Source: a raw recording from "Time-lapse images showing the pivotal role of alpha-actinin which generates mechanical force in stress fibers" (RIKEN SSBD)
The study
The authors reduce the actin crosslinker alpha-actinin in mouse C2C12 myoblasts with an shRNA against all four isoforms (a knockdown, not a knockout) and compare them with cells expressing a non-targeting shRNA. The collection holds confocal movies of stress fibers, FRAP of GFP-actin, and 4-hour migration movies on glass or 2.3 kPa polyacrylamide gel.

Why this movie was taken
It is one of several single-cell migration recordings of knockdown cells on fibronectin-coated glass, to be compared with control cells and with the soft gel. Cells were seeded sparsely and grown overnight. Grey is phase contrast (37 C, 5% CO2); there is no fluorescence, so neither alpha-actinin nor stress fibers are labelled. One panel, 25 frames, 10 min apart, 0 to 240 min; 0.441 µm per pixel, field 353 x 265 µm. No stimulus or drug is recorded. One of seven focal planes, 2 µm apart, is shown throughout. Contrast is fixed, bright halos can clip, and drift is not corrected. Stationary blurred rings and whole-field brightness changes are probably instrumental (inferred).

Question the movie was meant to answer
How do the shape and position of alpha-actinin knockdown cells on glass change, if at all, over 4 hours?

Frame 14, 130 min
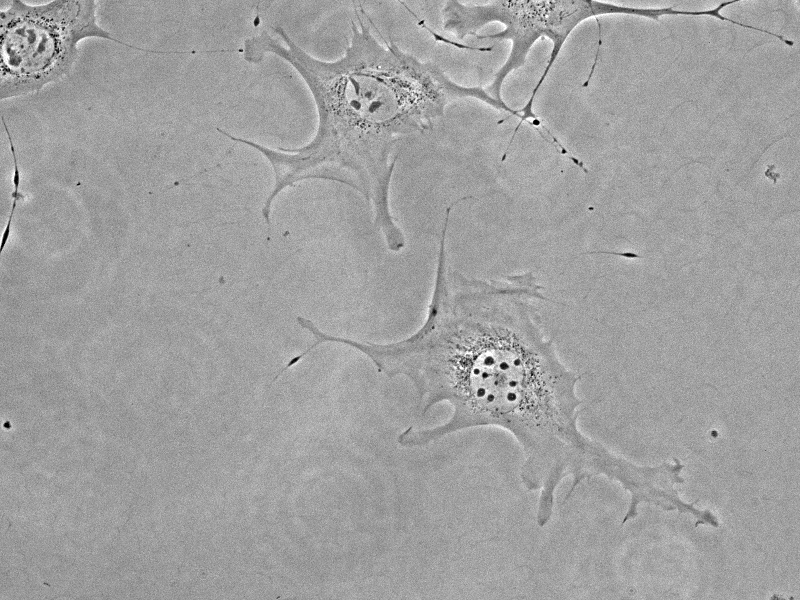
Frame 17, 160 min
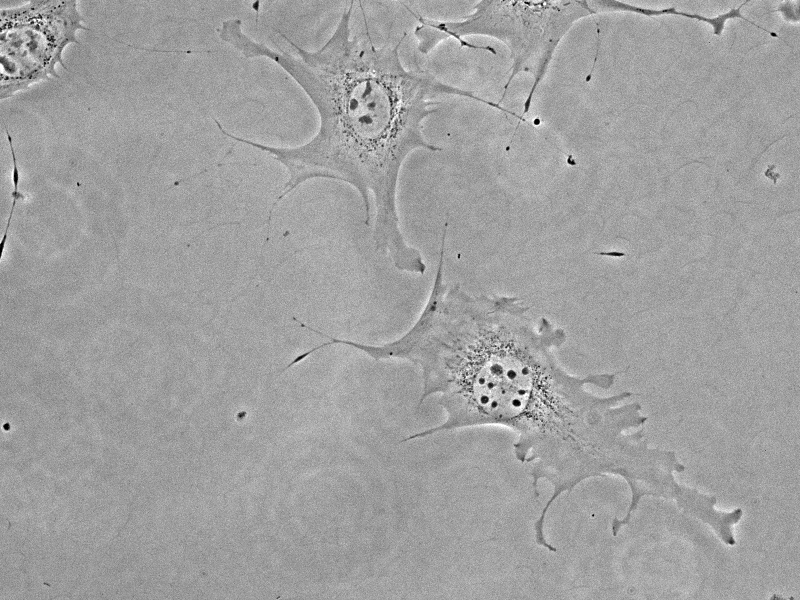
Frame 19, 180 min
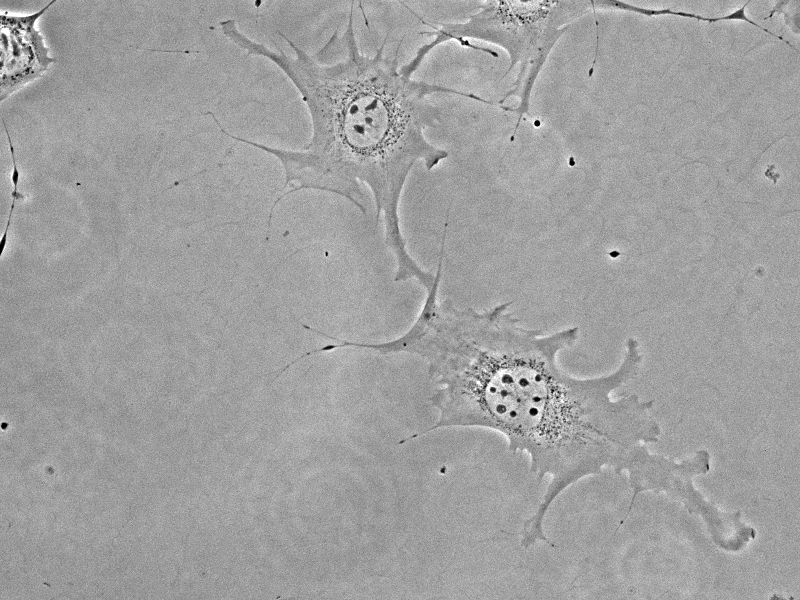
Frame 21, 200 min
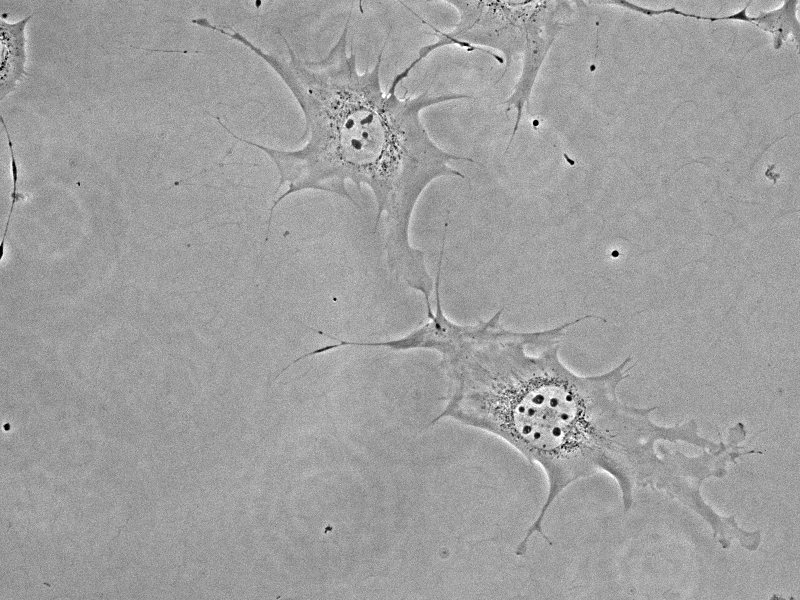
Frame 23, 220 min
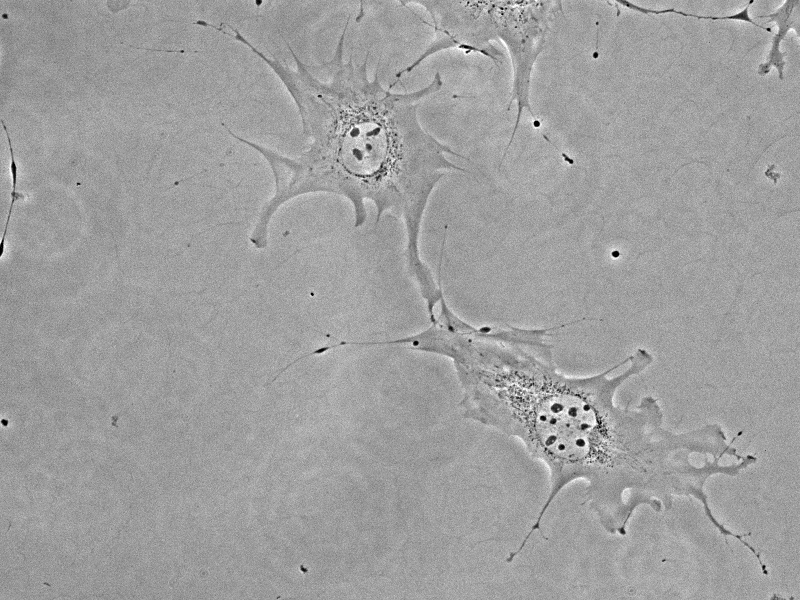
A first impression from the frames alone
Tip and flanking lamella appear to spread in antiphase. From 160 to 200 min the two adjacent front regions take opposite states in nearly every frame. At 160 min the tip is spread and the flank is cut by clefts. At 170 min the tip is spiky and the clefts fill. At 180 min the tip is spread and a bay bows into the flank. At 190 min the tip is spiky and a flank lobe spreads wide. At 200 min the tip is spread and the lobe is ragged. The notes list these events separately. Neighbouring protrusions are known to compete for membrane, actin or Rac, or through membrane tension, so a local seesaw is a plausible reading. Five frames are too few to exclude chance, and at 210 min both regions are ragged.

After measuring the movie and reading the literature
Arm-tip flicker only looks like a seesaw
The tip of one arm of a crawling mouse muscle precursor cell opens and collapses from one picture to the next, but the sheet beside it keeps growing in all five pictures, so the seesaw as described is not there, and a subtler link between the two is neither shown nor excluded.

The decisive tests, faster imaging with a Rac or tension reporter and blinded tracing of unselected neighbouring pairs, cannot be run here. What follows concerns one cell and one tip-flank pair.

This myoblast crawls towards the lower right behind a thick arm while a sheet fills in beside it. The first reader saw tip and sheet in opposite states.

The tip half is seen. Traced tip area goes 158, 94, 191, 84, 110 um2 from 160 to 200 min, reversing at every step, though the final spread tip is one small lobe. Drift and brightness jumps do not explain it.

The flank half is not. It grows in 4 of 4 steps, from 1112 to 1868 um2, and raw step signs oppose the tip in only 2 of 4. Spread-ness of the two regions is not opposed (change r -0.02). What survives is subtler: the flank grows faster when the tip shrinks, in 4 of 4 steps relative to mean growth (change r -0.97, P 0.042, the floor for four steps). Over all 10 steps it is -0.16, and +0.18 in the six outside the window. Shuffling the flank's own steps gives so extreme a window in 8.4%.

That null is weak. With growth this irregular, a planted one-for-one area trade would be detected in only 23% of simulations. Some results lean towards coupling: tip spread-ness against flank area, r -0.52, P 0.047, although both carry slow opposite trends, since the tip withers while the flank takes over the front. I therefore put chance plus slow handover at about 65% and local competition at about 30%.

Excerpting could have produced the claim: five frames were chosen because they alternated. Sampling could too, since whole-lamellipodium cycles near 10 min (cited in PMC3914813) equal the frame interval; this is inference. Only one focal plane is shown, and tracing was unblinded.

Two pairs chosen by eye were measured in other movies. A knockdown forked arm is anticorrelated over 25 frames (change r -0.56, P 0.004), but this depends on threshold and dividing line (17 of 27 settings). Control lobes give level P 0.040 but circular-shift P 0.30, and change P 0.21. Any role of the knockdown is untested.

Nearest known, opened: melanoma lamellipodia at opposite ends oscillating out of phase (PMC5436877). The source paper was not found; its record and the group's review passages do not describe alternation.

Verdict: tip flicker confirmed, alternating states not confirmed, competition not supported but not excluded.

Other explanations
Local competition for Rac, actin or membrane (about 30%, raised after the power test). For: 4 of 4 steps opposite relative to mean growth; forked arm in another knockdown cell; weak negative levels. Against: absent outside the window; tip losses of 63 and 107 um2 accompany flank gains of 219 and 321 um2, so area is not simply traded; no reporter. Tests needed and not runnable here: 10-30 s imaging, Rac or membrane-tension reporter, blinded tracing of unselected pairs in control and knockdown.
Delayed coupling: tip change follows flank change of the previous interval with r +0.68 (n = 9; one of five lags, uncorrected). Exploratory only.
Slow handover of direction: over 120-220 min the tip falls from 189 to 45 um2 while the flank grows from 246 to 1995 um2. Seen; explains negative levels, not a seesaw.
Measurement or imaging artefact (about 5%): no drift or brightness jump; tracing error matters for small steps such as +26 um2, less for 63-107 um2.
Knockdown effect: cannot tell.

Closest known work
Nearest: PMC5436877 (opened in passages): melanoma cells on fibronectin-coated post arrays, two lamellipodia at opposite cell ends oscillating out of phase, modelled as competition for shared Rac and Rho. Same: one protrusion grows as another shrinks. Different: opposite ends rather than neighbours, other cell type, PI3K hot spots used for classification. Left as new, if it were real: neighbouring protrusions in myoblasts, which is not shown.
PMC4900667 (opened in passages): neutrophils; membrane tension through PLD2 and mTORC2 lets protrusions inhibit one another; two-site competition is simulated.
PMC3914813 (opened in passages): transient lamellipodia; cites about 10 min for whole-lamellipodium cycles; bears on sampling.
PMC11347286 (opened in passages): same cells and knockdown, no protrusion alternation in passages read.
PMC10724141 (not opened; abstract): Rac then Rho in local protrusion-retraction cycles.
PMC13011933 (not opened; title): local competition between Ras/actin-driven protrusions.

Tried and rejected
Threshold segmentation of the whole front missed the flat lamella, so I traced by hand. The first automatic measurement of control lobes merged background and the other lobe (frame 3 upper lobe 604 um2; level r -0.53, change r -0.77) and is discarded; the redone version still misses thin spread tips. Flank opened fraction was insensitive (0.94-0.98) and cannot alone exclude small-cleft alternation. Change-correlation over 11 frames has only 23% power for a planted 1:1 trade with irregular growth, so it cannot exclude coupling. A check's random series lack the flank's trend; a check's shuffle keeps the real steps and gives 8.4%. The other three movies were viewed only; in a check a knockdown cell's left lobe gives way to an upper lobe once, without cycling.

